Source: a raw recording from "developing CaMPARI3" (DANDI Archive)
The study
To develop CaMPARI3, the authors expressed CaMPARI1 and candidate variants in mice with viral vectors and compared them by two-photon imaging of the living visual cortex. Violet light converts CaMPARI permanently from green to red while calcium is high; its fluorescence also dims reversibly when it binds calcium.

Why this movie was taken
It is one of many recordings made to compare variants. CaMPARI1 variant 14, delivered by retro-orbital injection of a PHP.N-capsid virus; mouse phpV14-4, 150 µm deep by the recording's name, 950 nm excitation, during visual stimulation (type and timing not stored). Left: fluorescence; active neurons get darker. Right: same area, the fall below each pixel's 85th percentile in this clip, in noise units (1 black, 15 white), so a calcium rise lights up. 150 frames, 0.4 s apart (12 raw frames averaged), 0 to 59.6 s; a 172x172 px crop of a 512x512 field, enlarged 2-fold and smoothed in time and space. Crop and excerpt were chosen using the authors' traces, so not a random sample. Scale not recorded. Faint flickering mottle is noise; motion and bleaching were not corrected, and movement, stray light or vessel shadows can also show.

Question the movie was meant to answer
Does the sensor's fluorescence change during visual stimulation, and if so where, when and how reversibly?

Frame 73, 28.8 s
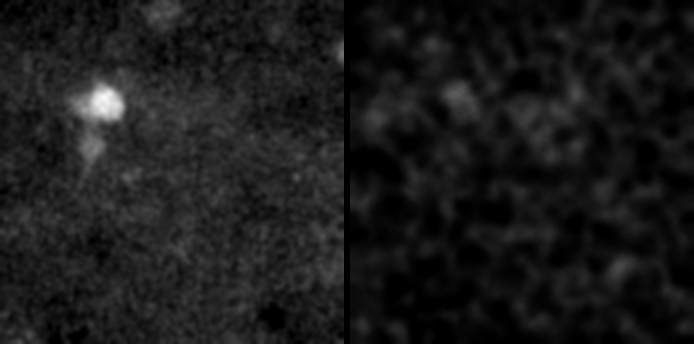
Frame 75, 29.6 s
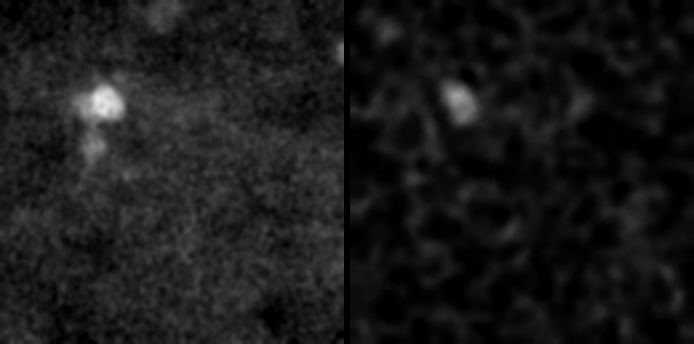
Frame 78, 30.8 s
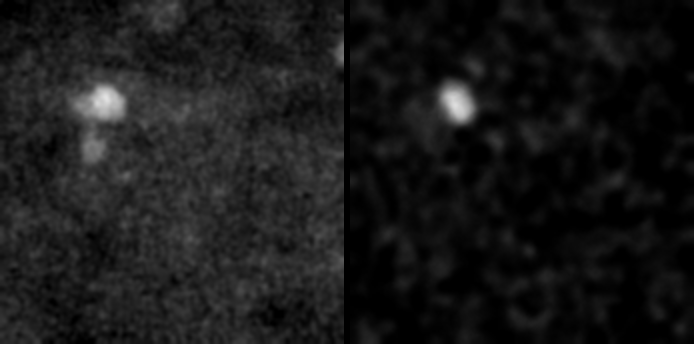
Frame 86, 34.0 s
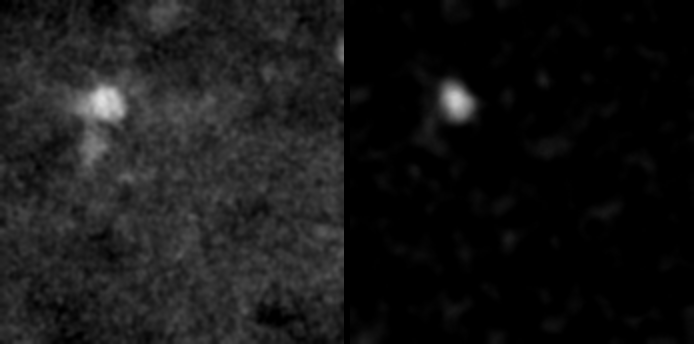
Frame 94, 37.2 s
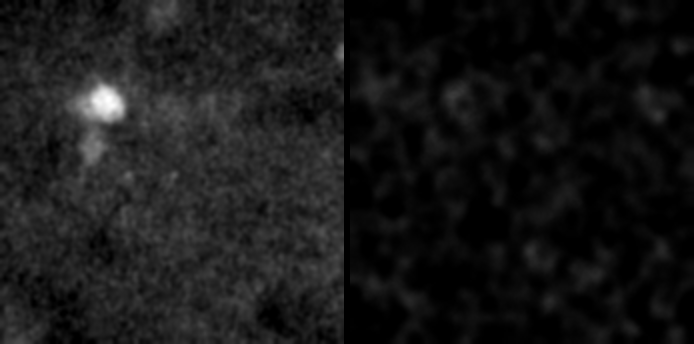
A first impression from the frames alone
The soma may recover faster than the published calcium-release rate of purified CaMPARI1 allows. Seen: the soma's deficit roughly halves between 34.0 and 35.2 s, is a trace at about 36 s and is gone by 36.8 s. The soma gains more than 20% from 34.0 to 36.4 s, while tissue and neighbour change only a few percent. Known: purified CaMPARI1 releases calcium with a time constant near 3.4 s (PMC6202339), as cited in the notes. Inference: unbinding that slow would leave about half of the 34.0 s signal at 36.4 s even if calcium vanished at once. This corrects the notes and summary, which called the two paces compatible. Variant 14 may release calcium faster, body temperature may speed release, or a focus shift may exaggerate the recovery: the neighbour changes shape from tapered to compact in this interval. The deficit map also reads zero before recovery is complete, because it is measured from an 85th-percentile reference.

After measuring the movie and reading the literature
Fast sensor recovery, but no rate limit broken
A labelled mouse neuron brightens back within a few seconds after a calcium signal, somewhat faster than a simple reading of the sensor's published release rate predicts, but the movie cannot show that the rate is exceeded because the calcium-free brightness is unknown.

The deciding tests could not be run: purified variant 14's release rate at 37 °C, the cell's calcium-free fluorescence, and correction for axial movement. Only the recovery is established; its mechanism is inferred.

The recovery is real, in one event of one cell. After background subtraction the soma rises from 198 to 264 between 34.0 and 36.4 s, while tissue and neighbour rise 0.5% and 1.5%. The soma scales almost uniformly without lateral shift, but the neighbour's pattern changes, so some axial movement remains possible. Under one automatic measure, 9 of 12 regions in 4 of 5 other movies recover faster than this soma; one variant 14 cell does not, and variant 15 is partly whole-field.

The first reader said that the published CaMPARI1 rate would leave half the signal even if calcium vanished. That treats the brightest or 85th-percentile level as calcium-free. A sensor releasing calcium heads toward calcium-free brightness, which is higher if some sensor is bound at rest. If calcium fell to zero, 0.29 per second fits this recovery with a ceiling only 10% above the clip maximum. None of 13 regions makes that rate impossible, though some need ceilings up to 42% higher. So a strict violation is not shown.

Yet the reader's direction may be right. If calcium instead settles at a steady resting level, the same rate needs about 30% of the sensor bound there, near 90-100 nM calcium under assumed cooperativity, the upper edge of a reported range (excerpt only). Simulated sensors at 0.29 per second usually recovered in 3.0-3.8 s by the measure that gave 2.24 s here; 0.6 per second gave 1.8-2.3 s. This counts against my earlier account and favours moderately faster release. In the other direction, free-endpoint fits gave 2.5-3.1 s, the longest meeting the reader's refutation threshold, while rim pixels gave 1.5 s.

Faster release would be unsurprising: GCaMP6f releases calcium over four times faster at 37 than at 20 °C, and the nearest paper, PMC6202339, found that relative rates in neurons differed from purified protein.

Averaging 12 frames and smoothing cannot create a faster recovery of this length. Clipping and the percentile reference do shorten the apparent time, and the crop and excerpt were chosen for a strong dip. What is left as new is a rough recovery time in one variant 14 soma, not a release rate.

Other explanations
1. Temperature-accelerated release. For: GCaMP6f koff 2.4 to 11/s from 20 to 37 °C; speed shared by variants 14, 15 and 18; simulations favour koff near 0.6. Against: no CaMPARI temperature data found; stopped-flow temperature not found in the passages read. About 50%.
2. Variant 14 intrinsically faster than CaMPARI1. For: another CaMPARI1 mutant is four times faster. Against: variant 14's mutations and rate are not recorded; variants 15 and 18 are similar, and one variant 14 cell took 3.0 s. About 20%, may coexist with 1.
3. Published rate plus resting occupancy (account b). About 30%. PMC6202339 reports relatively high photoconversion of CaMPARI1 in resting neurons.
4. Axial movement exaggerating the rise: about 15% as a material contributor. Neighbour shape changes are for it; uniform gain without lateral shift is against. Not excludable from one plane.
5. Shared tissue or light change: tissue correlates with soma (0.56; increments 0.69). It varies by only a few percent, but dividing it out lengthens one fit to 3.1 s.
6. Display: clipping and the 85th-percentile zero shorten the apparent time (1.4 vs 2.4 s). Real bias, not the whole effect.

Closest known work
PMC6202339 (opened in part) is nearest: CaMPARI1 koff 0.29/s, Kd 135 nM, dF/F 5.9; in cultured neurons, relative unbinding rates of affinity variants depended on spike number and differed from purified protein. Same: sensor family and protein-versus-cell discrepancy. Differs: not variant 14, not recovery times in living cortex.
PMC9871923 (opened in part): CaMPARI1 dimming in mouse V1 at 950 nm. Same set-up and reversible dimming; no recovery constants in the passages read.
PMC5138832 (opened in part): GCaMP6f koff rises over fourfold on warming. Same principle, different sensor.
PMC10570384 (opened in part): CaMPARI in freely moving mice; no kinetics in the passages read.
PMC8436763 (search excerpt only): resting presynaptic calcium 10-100 nM.
Left as new: only a rough in vivo recovery time, about 2-3 s, in one variant 14 soma; not a release rate.

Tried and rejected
- 'Recovery simply stops early at rest', my first-report argument: rejected by the two-state calculation. A resting level needs about 30% bound, not 11-21%.
- Simulation with the same slope measure as a control: it separates koff 0.29 (3.0-3.8 s) from 0.6 (1.8-2.3 s) and 1.0 (about 1.4-1.6 s) under its assumptions; the printed output was cut off after part of koff 1.0, so the inactive-structure check was not seen.
- Lateral motion as sole cause: no shift needed for frames 83 to 91.
- Clipping as sole cause: refilling kept the rise.
- Stimulus locking: the variant 18 movie has an 8.0 s cycle (R2 0.74 cells, 0.85 rest of field), but R2 is 0.08 here, so stimulus offset and calcium fall cannot be timed.
- Not possible: raw 30 Hz fit, axial correction, purified variant 14 at 37 °C, calcium-free calibration.

